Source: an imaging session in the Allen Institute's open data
# Six loud pictures and two quiet ones: a probable novelty signal in mouse visual cortex

A mouse watched eight photographs, and her primary visual cortex treated them as two kinds. Six of them each drove about a quarter of the neurons. The other two drove the deeper cells moderately and left the upper cortex almost silent. A small population, found at all depths but proportionally commonest at the top, preferred all of the six to either of the two. The mouse drew the same line: in the first half hour, she reported 88% of changes to one of the six and 38% of changes to one of the two.

The likeliest explanation is that the six were new to her and the two were old. The quiet pictures are numbers 83 and 111 in the Allen Institute's collection. As I recall the design of that collection, these are the two that this set shares with a companion set used in training. The session's records do not give her history or the pictures themselves, so familiarity is an inference, and two physically feeble pictures remain a rival. I will call the groups "the six" and "the pair", and number the pictures by how many neurons they drove.

## The circuit and the experiment

Primary visual cortex receives input from the thalamus mainly in its middle layer, which drives the layers above and below. Layer 1, at the surface, holds a sparse population of inhibitory neurons among long-range fibres from other brain regions. Other work shows that experience changes the balance of this circuit. Familiar pictures evoke less activity than new ones in upper-layer excitatory cells. Inhibitory neurons that express the peptide VIP are driven by new pictures and suppressed by familiar ones (Garrett and colleagues, eLife, 2020).

In this six-month-old female, neurons of all classes made a calcium indicator confined largely to the cell body. Two-photon imaging followed 3,792 neurons in eight planes beneath one patch 400 µm wide, about 11 times a second. The recorded depths, which may understate the true ones, ran from 28 to 260 µm. The top plane had the scattered cell bodies typical of layer 1 and its lower border; the other planes cannot be assigned firmly to layers. "Upper" below means the three planes down to 104 µm, and "lower" the four from 161 µm down. Activity is given as ΔF/F, the fractional change in a cell's fluorescence.

For an hour, pictures flashed for a quarter of a second with half a second of grey between them. One picture repeated, typically 14 times, and then another took over. Licking at the change earned water. There were 271 changes, and 159 flashes were left out without warning. Five minutes of grey screen preceded and followed the task, and a film ended the session. The head-fixed mouse could run on a disc, and did so for about two-thirds of the task.

## The pair fades on the way up

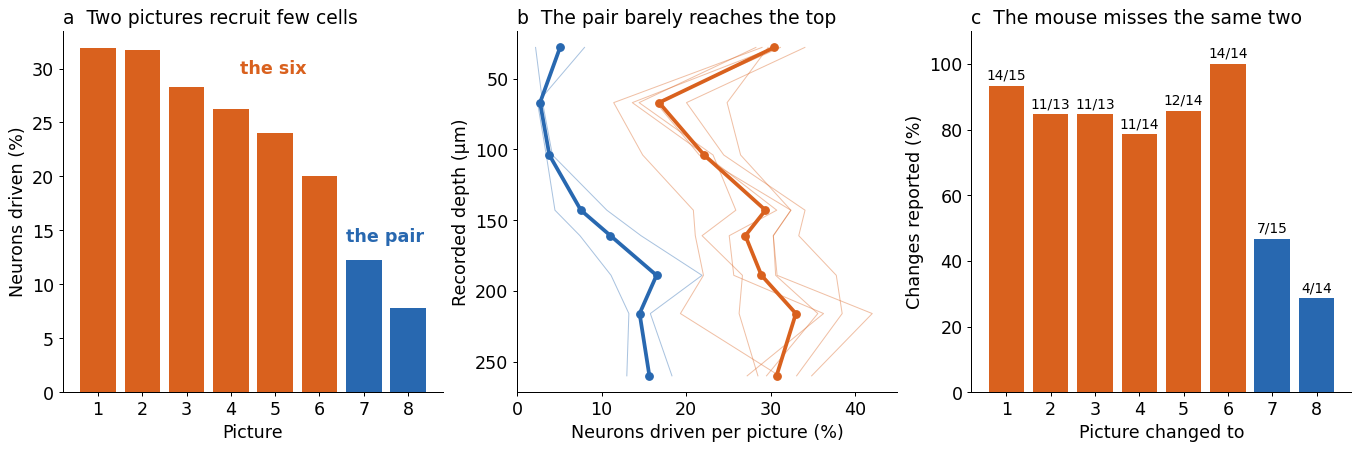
Most neurons were visual and choosy. In all, 72% were driven by at least one picture, meaning a reliable rise of more than 0.1 ΔF/F, and 60% of those were driven by only one or two. Each of the six recruited 20–32% of the population. The pair recruited 12% and 8%.

The gap widened toward the surface. In the lower planes an average member of the six drove 30% of neurons, and a member of the pair drove 14%. In the upper planes the figures were 21% and 3.5%. The mean response to the six was the same in both zones, 0.07 ΔF/F. The response to the pair was 36% of that in the lower planes and only 15% in the upper ones.

Behaviour did not create the gap, but it shaped it. With the mouse running at matched speeds and not licking, the pair reached 60% of the response to the six below and 27% above. When she stood still, the six still evoked 0.05 ΔF/F, but the mean response to the pair vanished in both zones. The gap was present in the last ten minutes as well as early on.

If the lower planes include the input layer, the upper layers exaggerate a difference that they inherit. Learned inhibition could do this: in other mice, familiar gratings recruit somatostatin-expressing inhibitory neurons (Hayden and colleagues, Journal of Neuroscience, 2021). A high firing threshold in upper-layer cells would also turn a modest input into almost no output, with no learning required. This session cannot separate the two mechanisms.

## Some cells signal the class of a picture

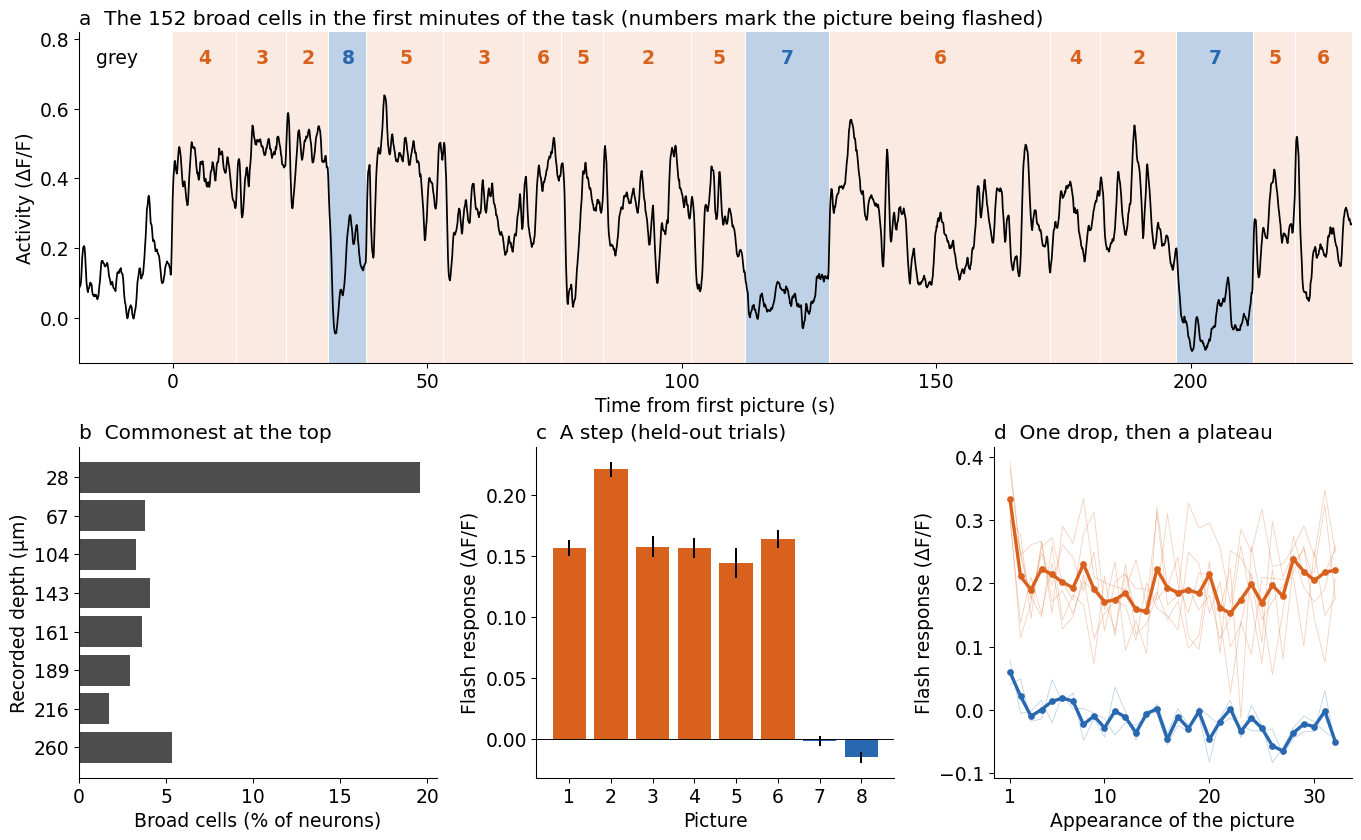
Alongside the choosy neurons were 152, or 4%, that were reliably more active during every one of the six than during either of the pair. I will call them broad cells. None of the other 27 ways of setting two pictures aside gave more than 40 such cells, and shuffled picture labels gave none. Only 33 cells preferred both of the pair to all of the six.

As a group, their tuning was a step. Cells picked on half the trials responded on the other half with 0.14–0.22 ΔF/F to each of the six, and with 0.00 and −0.02 to the pair. Picture 6, the weakest of the six for the population, drove them as well as picture 1, which recruited the most neurons. Single cells still had favourites: they typically answered their best of the six three to four times as strongly as their worst, and only about 30% were driven by all six. Just before the next flash the group still stood at 0.15 during the six and 0.03 during the pair, perhaps partly because calcium lingers. The surrounding tissue responded more weakly and less selectively, so the signal belongs to the cell bodies.

Broad cells made up nearly a fifth of the sparse top plane, against 3.4% elsewhere, although more than 80% of them lay below it. They were already a loose team before the first picture appeared. On the opening grey screen their average pairwise correlation was 0.059, against 0.018 for comparable neurons, and a smaller excess survived allowing for running and population-wide fluctuations. Running raised their response to the six by half or more, and their activity sagged while the mouse collected a reward.

My guess is that many of those near the surface are inhibitory neurons, of the layer 1 and VIP classes. Their position, their breadth and their likeness to VIP cells in other studies all point that way. Layer 1 interneurons in auditory cortex also lose responsiveness to repeated sounds that predict nothing (Abs and colleagues, Neuron, 2018). VIP cells inhibit other inhibitory cells, so they could open the upper layers to unfamiliar input. No marker identified any cell here, and the group is probably mixed.

## Responses fade on more than one clock

The fastest loss took one flash. When the picture changed to one of the six, the first flash evoked 3.1 times the response to later repeats in the top plane, 2.3 times across the upper planes, and 1.6 times in the lower planes. By the second flash the excess was gone. The gradient was also there on changes that the mouse ignored, so it does not depend on licking or reward.

A second loss happened once per picture. Over the opening flashes of a picture's first appearance, the broad cells responded to the six with 0.33 ΔF/F. On its second appearance they gave 0.21, and all six pictures showed a fall. A first encounter of only 10 to 25 flashes was enough. This is unlikely to be just excitement at the start of the task. Picture 1 happened not to appear until 4.4 minutes in, yet it drew 1.9 times its usual response, while the pictures just before and after it drew no more than theirs.

Then the decline stopped. On the last five appearances, after hundreds of flashes of each picture, the broad cells still gave 0.21. An hour of viewing did not turn the six into anything like the pair.

The first-encounter effect suggests a memory, but it does not show which pictures were new. Across all neurons, the six fell from 0.13 ΔF/F on first appearance to 0.08 later, and the supposedly familiar pair fell almost as far, from 0.06 to 0.02. Short-lived synaptic depression would explain the one-flash loss, and a more durable, picture-specific change would explain the second. If the silence of the pair is learned, it probably needs days, or sleep.

## The mouse misses changes that her cortex registers

In the first half hour the mouse reported 73 of 83 changes to one of the six, but only 11 of 29 changes to one of the pair. The direction mattered. She caught 22 of 24 changes from the pair to the six, and 9 of 25 in the reverse direction, although the same kinds of picture had to be told apart. She also licked wrongly at 15% of repeats of the six, against 5% for the pair, though two of the six showed no such excess.

The cortex did not lack the information. The pattern of activity in the first 0.2 seconds identified the picture on 99% of held-out flashes. It did so on all 69 changes to the pair, including the 18 that she missed while working well. Even the nearly silent upper planes were sufficient.

What the pair lacked was bulk. Averaged over all neurons, the early response to a change to the pair was 0.054 ΔF/F. That is no more than the 0.063 evoked by a mere repeat of one of the six, and far below the 0.134 evoked by a change to one. A downstream circuit that triggers a lick on a surge of activity would make errors in just this direction. Models built on adapting synapses partly reproduce such asymmetries in this task (Hu and colleagues, PLoS Computational Biology, 2021).

Bulk is not the whole account. She licked more often at changes to the pair than at repeats of the six, despite their similar totals, and caught all 14 changes to the weakest of the six. For a given picture, the size of the response did not reliably predict a hit. And after about 40 minutes she largely stopped working while the cortex carried on. Among changes to the six that arrived as she ran, her hit rate fell from 86% to 4%. The broad cells' early response held, at 0.35 before and 0.37 after, once an unexplained brightening of the whole field by about a quarter is allowed for. The decision to stop was probably made elsewhere in the brain.

## The lower planes mark the end of a picture

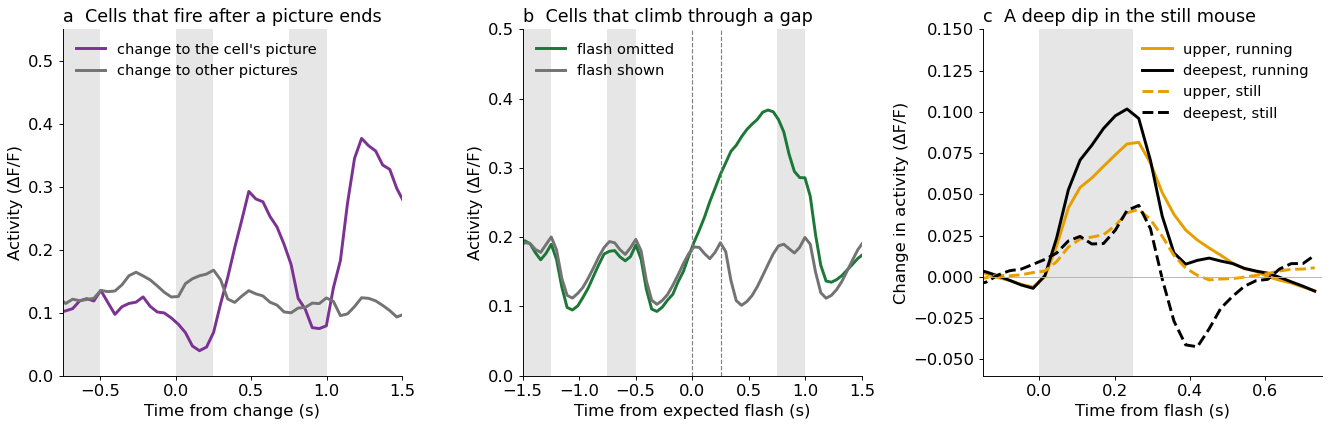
The grey between flashes had its own cells. In 244 neurons, particular pictures evoked activity only once they had gone. On average these cells were pushed down while their picture was on, then rose to a peak about a quarter of a second after it vanished. They made up 10% of the lower planes and 2% of the upper ones. They did this after the very first flash of a new run, so they were not anticipating a repeat. Rebound from selective inhibition would explain them. So would a receptive field for which the disappearance of that picture is the preferred change in light.

What followed a flash also depended on the animal's state. Running nearly doubled the response of driven cells to their best picture, from 0.20 to 0.38 ΔF/F, in line with its well-known effect on visual gain. Less expected was what happened when the mouse stood still. About 0.15 seconds after each picture ended, the two deepest planes dropped 0.04 below their pre-flash level, a dip as large as their response to the picture. It involved 40% of the neurons there and 7% in the upper planes. During running, about a fifth of the deep cells still dipped, but the average stayed above baseline.

The dip may be a wave of inhibition, or a brief withdrawal of thalamic drive, that the aroused cortex partly resists. Either way, the same flash leaves the deep circuit in a different condition depending on whether the animal is moving.

## A missing flash lets a climb continue

When a flash was omitted, 310 neurons, or 8%, became more active. They were commonest in the deepest plane, at 17%, and rarest at middle depth, at 4%. They included 44 of the broad cells, which fits the known behaviour of VIP neurons.

This looks like surprise, but the timing argues otherwise. The climb began about 0.3 seconds before the flash was due, as it did in every ordinary gap. It passed through the due time without a kink and went on until the next picture cut it off. Of these cells, 74% were more active on a long grey screen than during the task, against 26% of other neurons.

They are probably recovering from a suppression that each flash leaves behind. Two-thirds were driven by some picture, and the group was quietest just after a flash ended, at the time of the deep dip. Electrical recordings in the same task likewise found uninterrupted ramps in visual cortex (Nitzan and Buzsáki, Science Advances, 2025). Simple recovery is not quite enough, however. The climb reached 0.37 ΔF/F on average, above the 0.19–0.28 that the same cells held on prolonged grey. That overshoot could be a rebound or a slowly building expectation.

## With nothing to see, the cortex follows the legs

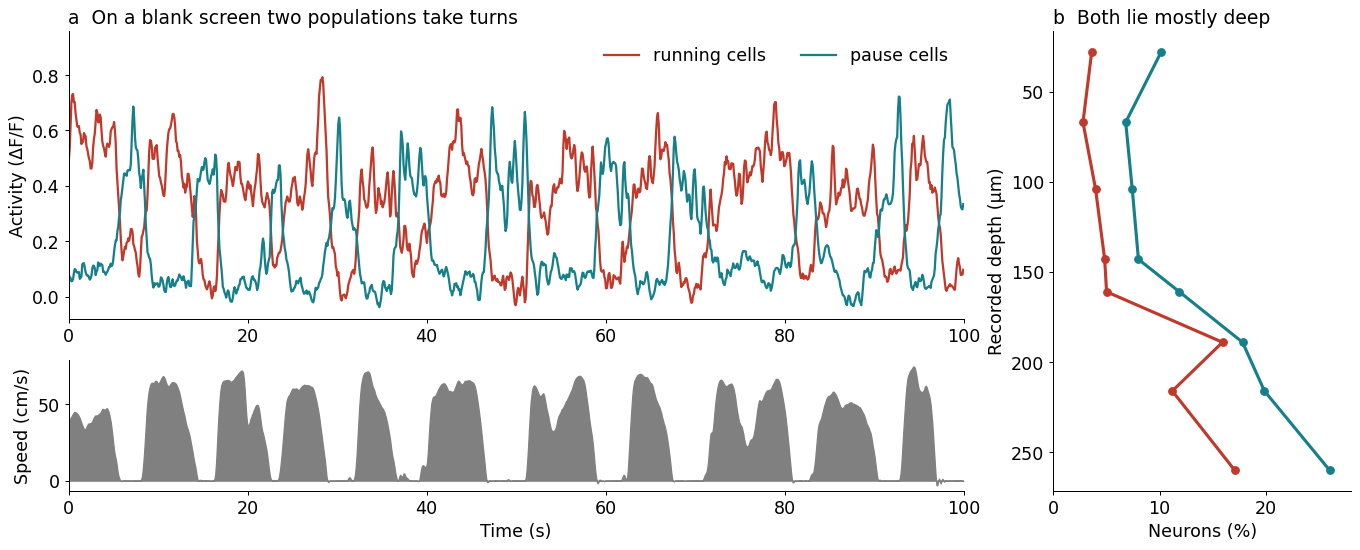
On the grey screen after the task, the mouse made 35 sprints of about five seconds each, separated by pauses of two to three seconds. Mean activity barely changed between the two states, but different cells supplied it. Running raised the activity of 318 neurons (8%), and 514 (14%) were more active in the pauses. Chance would give about two or fewer of each. The strongest members, picked on the first half of this period, alternated through the second half with a correlation of −0.79.

Both groups lay mostly deep. Together they made up 31% of the lower planes and 11% of the upper ones. They were intermingled, and the tissue around them hardly changed in brightness. The pause cells lost their preference during the film, mainly by firing less in the pauses: their running-minus-still difference went from −0.23 to +0.02 ΔF/F, while the running cells kept most of theirs. A mechanical shift of the brain should not depend on what the screen shows.

The picture code left little trace in this spontaneous activity. Cells that preferred the same picture were more correlated than other pairs, but only by about 0.002 before the task and 0.003 after it, once running and shared fluctuations were allowed for. Without visual drive, these neurons were organised far more by behavioural state than by what they liked to see. Motor or neuromodulatory input may excite one deep population, while the other fires only when both running and visual input let up. Pupil size was not available, and the sprints also tripped the lick sensor, so running cannot be told apart from arousal or mouth movements.

## What this suggests

In this one column of one mouse, the depths did different jobs. The lower planes responded to all eight pictures, marked their endings and followed the animal's movement. The upper planes stressed what had just changed and, probably, what was unfamiliar. The mouse's choices resembled that emphasis more than the nearly perfect record of picture identity, though nothing here shows that it caused them.

The novelty reading makes two predictions. Over further days with these pictures, the broad cells should fall silent to the six, and her bias against the pair should shrink. In a mouse trained on this set from the start, the split should be absent. If it persists in both cases, the broad cells are detecting some physical feature that the six happen to share.

